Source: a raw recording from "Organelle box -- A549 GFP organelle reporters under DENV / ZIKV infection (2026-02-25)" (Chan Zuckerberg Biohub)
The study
Live human lung adenocarcinoma A549 cells, each well carrying one GFP-tagged organelle marker, were imaged in 3D every 6 h on an Andor Dragonfly spinning-disk confocal in two uninfected wells, one Dengue-infected well and one Zika-infected well. Filming began a few hours after virus was added to the infected wells; no dose is given.

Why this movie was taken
It is one of 18 uninfected control fields for this marker (wells A1 and B1; this is B1), for comparison with 9 Dengue and 9 Zika fields. It was not chosen for what it shows and may be uneventful. Left: GFP-tagged EDC4, a P-body marker, as the archive's maximum projection, which may not span the cells' whole depth (gamma 0.7, fixed contrast, reduced in size; brightest parts can saturate). Right: label-free phase of the same field, one plane, reconstructed from brightfield. There is no nuclear or infection channel. 0.352 µm per pixel, so each panel is about 210 µm wide. Only 4 frames, at 0, 6, 12 and 18 h after the first; cells can move, divide or detach unseen between them. No correction for bleaching, drift or focus was added.

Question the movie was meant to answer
Without virus, how do the EDC4-GFP signal (level, distribution, any puncta) and the cells' number, shape and arrangement compare across the four time points?

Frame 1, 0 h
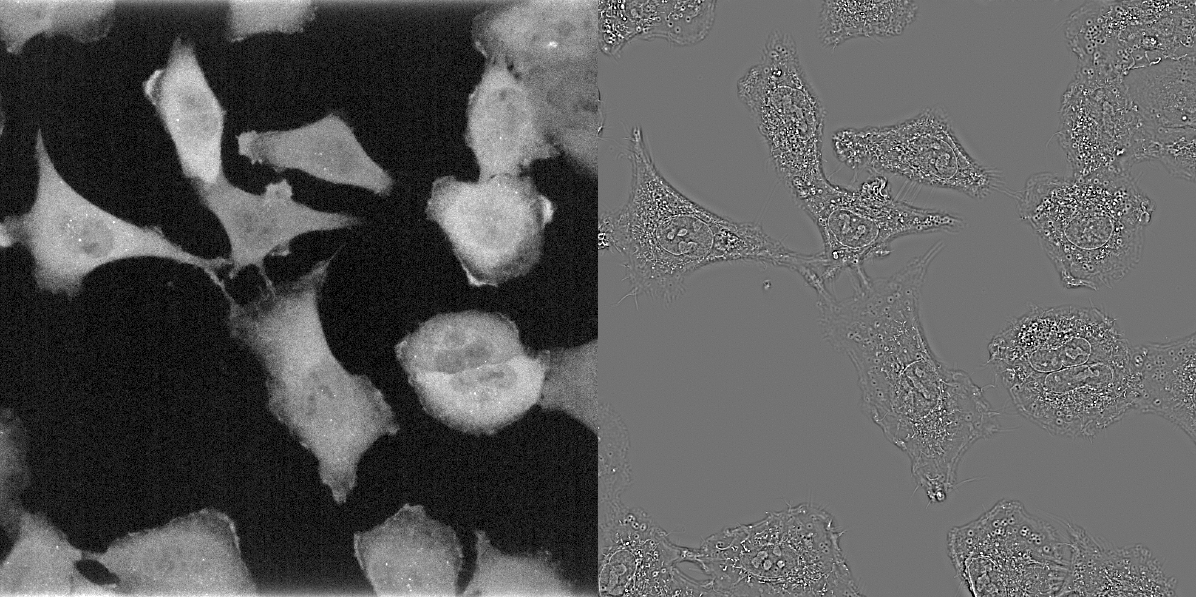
These A549 lung carcinoma cells carry GFP on EDC4, the scaffold that helps bring the decapping enzyme DCP2 together with its activator DCP1. From other work, EDC4 exchanges between a dispersed cytoplasmic pool and P-bodies, condensates of translationally repressed mRNA and decay factors that grow or dissolve as the supply of untranslated mRNA changes. Flaviviruses can disturb P-bodies, so this uninfected field shows how much EDC4 and cell arrangement vary without virus.

At the start most EDC4 signal is dispersed: it fills the cytoplasm and is only somewhat weaker over nuclei, though autofluorescence could contribute to this haze. Sparse, tiny puncta, a few per cell at most in many, are probably P-bodies, and the smallest may be lost in noise. Total signal differs between neighbours, reflecting expression, cell thickness or both.

The cells are well attached and subconfluent, with wide free substrate between them. Several are elongated or triangular with tapered processes, and others have ruffled margins, consistent with active spreading and migration. Phase shows intact nuclei with nucleoli and granule-rich cytoplasm. Two closely apposed cells, flattened against a shared boundary, may be recent daughters, although their division was not filmed.

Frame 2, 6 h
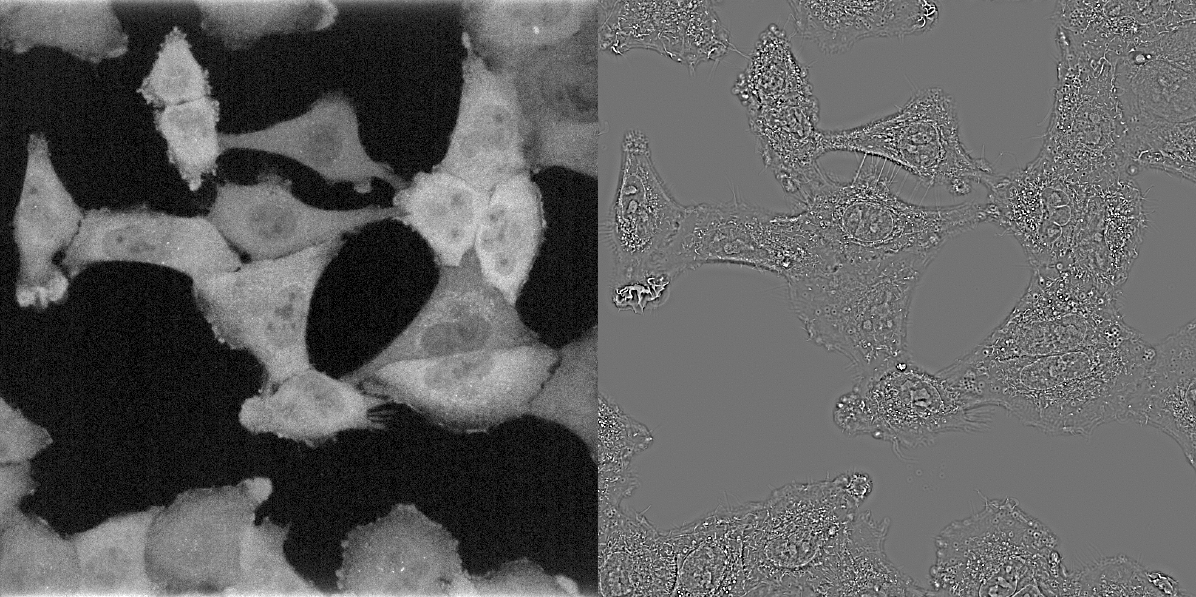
The population is growing and knitting together. In at least four places, single cells present at 0 h have been replaced by two adjacent cells of similar EDC4-GFP level: the tall upper cell, the left triangular cell, the rounded cell at right and the large central cell. Division during the unfilmed six hours is the likeliest cause, although a migrating neighbour could explain some pairs. Covered area has risen from about 38% to 49% of the field, no faster than cell number (roughly 19 to 27), so added cells rather than larger ones account for the gain. Cells have extended processes onto one another, enclosing bare substrate about 60 µm long. Fine fibres between neighbours and at trailing margins suggest ongoing adhesion and retraction.

EDC4 remains mostly dispersed, with clearer nucleolar exclusion, and bright discrete puncta have fallen by more than half. In U2OS cells P-bodies dissolve at mitosis, re-form as daughters separate and are fewer in G1 than in S/G2 (PMC3534667), so recent division may contribute; a change in focal depth could also hide them. In the closely apposed pair both cells have elongated and dimmed by roughly a fifth to a quarter, probably partly through thinning, and the upper one, already the dimmer, now shows faint perinuclear speckles. These could be P-bodies, but its granule-rich phase texture makes autofluorescent granules an alternative.

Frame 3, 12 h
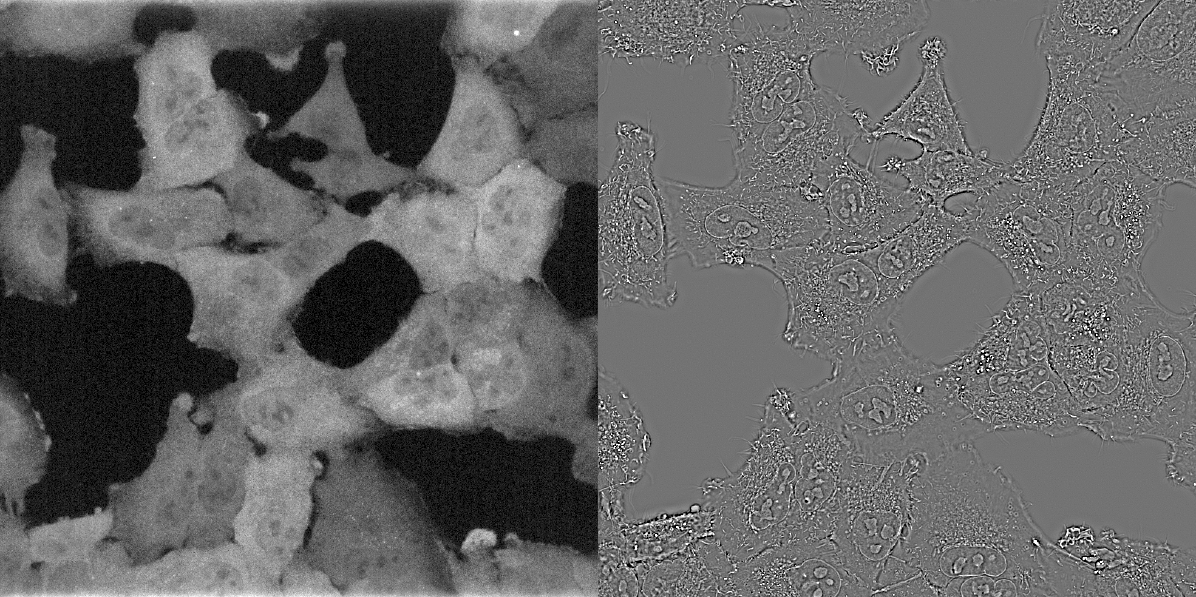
The cells are closing into a more continuous sheet, now covering about two thirds of the field, by migrating, re-spreading and probably dividing. The lower group has advanced across bare substrate to meet the central cells, one of its members extending a broad, thin lamella, and the enclosed gap has shrunk by about a quarter. The bright upper pair has flattened from two compact cells into a wide patch with closely apposed nuclei, which fits daughters re-spreading after mitosis. Extra nuclei beside the dim central cell and under the upper triangular cell suggest further divisions, though incoming neighbours could account for some. The right-hand apposed pair has become a cluster of four, beside a dimmer neighbour that has moved in. If both members divided, they were probably not newborn sisters at 0 h, because A549 cells usually need most of a day per cycle.

EDC4 remains mostly dispersed, with only a few puncta, including several persisting in the left-central cell. One cell of the right-hand cluster has a brighter, ill-defined patch beside its nucleus, over densely granular cytoplasm, so it may be thicker cytoplasm or autofluorescent granules rather than P-bodies. EDC4-GFP is about 14% lower per covered area than at 6 h, most plainly in flattened cells, where thin cytoplasm would fill less of each optical section; bleaching could add to this. P-bodies therefore show no clear field-wide assembly as the cells become crowded.

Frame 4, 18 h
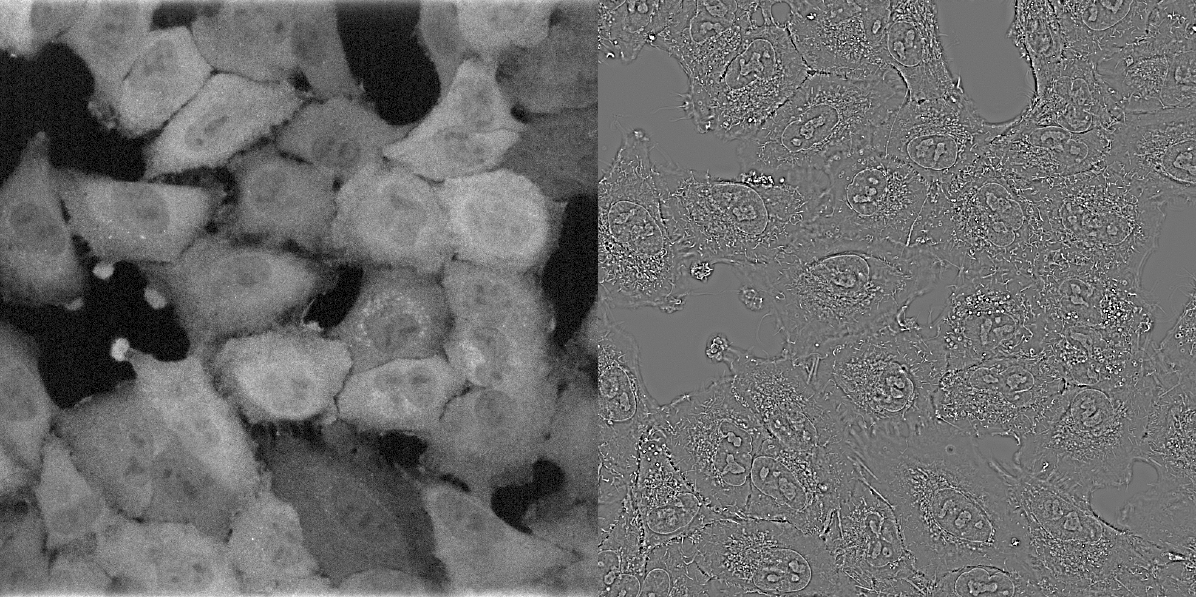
The cells have nearly completed a continuous sheet, covering a little over four fifths of the field, by lamellar spreading, migration and probably division or entry from outside the field. The central gap has lost more than three quarters of its area and is now under 30 µm long, and cells have filled most of the upper opening and lower free space. The bright upper pair has separated into two polarised cells, as daughters could after re-spreading, and many cells now look compact and polygonal, with fine protrusions bridging narrow seams. Small rounded, EDC4-positive bodies lie in the left gap, one still joined to a cell tip; they are probably retracted tips or shed blebs, with no obvious dying cell beside them.

EDC4 stays largely dispersed, with its level per covered area almost unchanged since 12 h, and the left-central cell keeps its puncta. A dim cell beside the central gap shows a clear ring of perinuclear spots. It lies where the dim, granule-rich member of the right-hand pair carried fainter perinuclear speckles at 6 h, so it may be that cell's descendant, and the pattern has probably sharpened rather than arisen anew. A neighbour in the same cluster still has a bright patch beside its nucleus. These could be P-bodies, but the granule-rich phase texture of both cells makes autofluorescent lysosomes or lamellar bodies plausible. Such cell-to-cell variation therefore occurs without virus.

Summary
EDC4 scaffolds mRNA decapping and, from other work, exchanges between dispersed cytoplasm and P-bodies as the supply of untranslated mRNA changes. Here uninfected A549 cells kept most EDC4-GFP dispersed while they multiplied and spread toward confluence. At 0 h the cells were subconfluent, many elongated or triangular, with sparse tiny puncta that are probably P-bodies. By 6 h several single cells had been replaced by adjacent pairs, probably daughters, and neighbours had linked into a ring around bare substrate about 60 µm long; bright puncta had fallen by more than half. By 12 h the lower cells had advanced to meet the central group, the bright upper pair had flattened, and the right-hand pair had become four cells. By 18 h the upper pair had separated, the central gap was under 30 µm long, and a nearly continuous sheet of mostly compact, polygonal cells remained broken only by small openings. Puncta stayed sparse, apart from perinuclear speckles in a granule-rich cell, faint at 6 h and clearest in a probable descendant at 18 h. No cell was clearly seen dying.

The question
The movie answers this partly. Cell number and arrangement are clear: cells roughly double from 0 to 18 h (about 19 to 38, including those cut by the edge), by division and perhaps entry. Covered area also doubles, from 38% to 82%, so the average cell footprint changes little while isolated, tapered shapes become a crowded, polygonal sheet (compare all four frames). EDC4-GFP per covered area falls by about a quarter, mostly by 12 h. Two other uninfected fields fall by about 13% and 17%, so this modest decline needs no virus; thinning, dilution by growth, autofluorescence and bleaching are not separable. Distribution stays mainly cytoplasmic, with weaker nuclei. Bright puncta are most frequent at 0 h and sparser per covered area afterwards, as in both other fields. Early handling, cell-cycle state or focal depth could explain that shared fall, and the faintest puncta remain near noise. Even three fields do not fully define normal variation.

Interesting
1. The nuclei retain signal, with nucleoli darker, especially at 6 and 12 h. Some EDC4-GFP may be nucleoplasmic; overlying cytoplasm or autofluorescence could contribute. Moderate confidence in the pattern, low in its meaning. Test with single optical sections, untagged cells and EDC4 knockdown.

2. At 18 h a dim, granule-rich cell by the central gap has clustered perinuclear spots. Fainter speckles already surround the nucleus of the dim, granule-rich member of the right-hand pair at 6 h, and a bright patch lies beside a nucleus in the same cluster at 12 and 18 h, so one lineage may carry the pattern. The spots could be P-bodies, or autofluorescent lysosomes or lamellar bodies. Moderate confidence in the pattern, low in its identity. Test with DCP1A or DDX6 staining, LysoTracker, an empty-channel control, and cycloheximide, which should dissolve P-bodies.

3. The central gap has smooth, concave margins at 6 and 12 h, shrinks by about a quarter between them, then loses over three quarters of the remainder by 18 h. Cells may pull on a shared actin cable before crawling in or dividing. Closure is clear, its mechanism a guess. Test with frequent imaging of F-actin and myosin, plus blebbistatin or Arp2/3 inhibition.

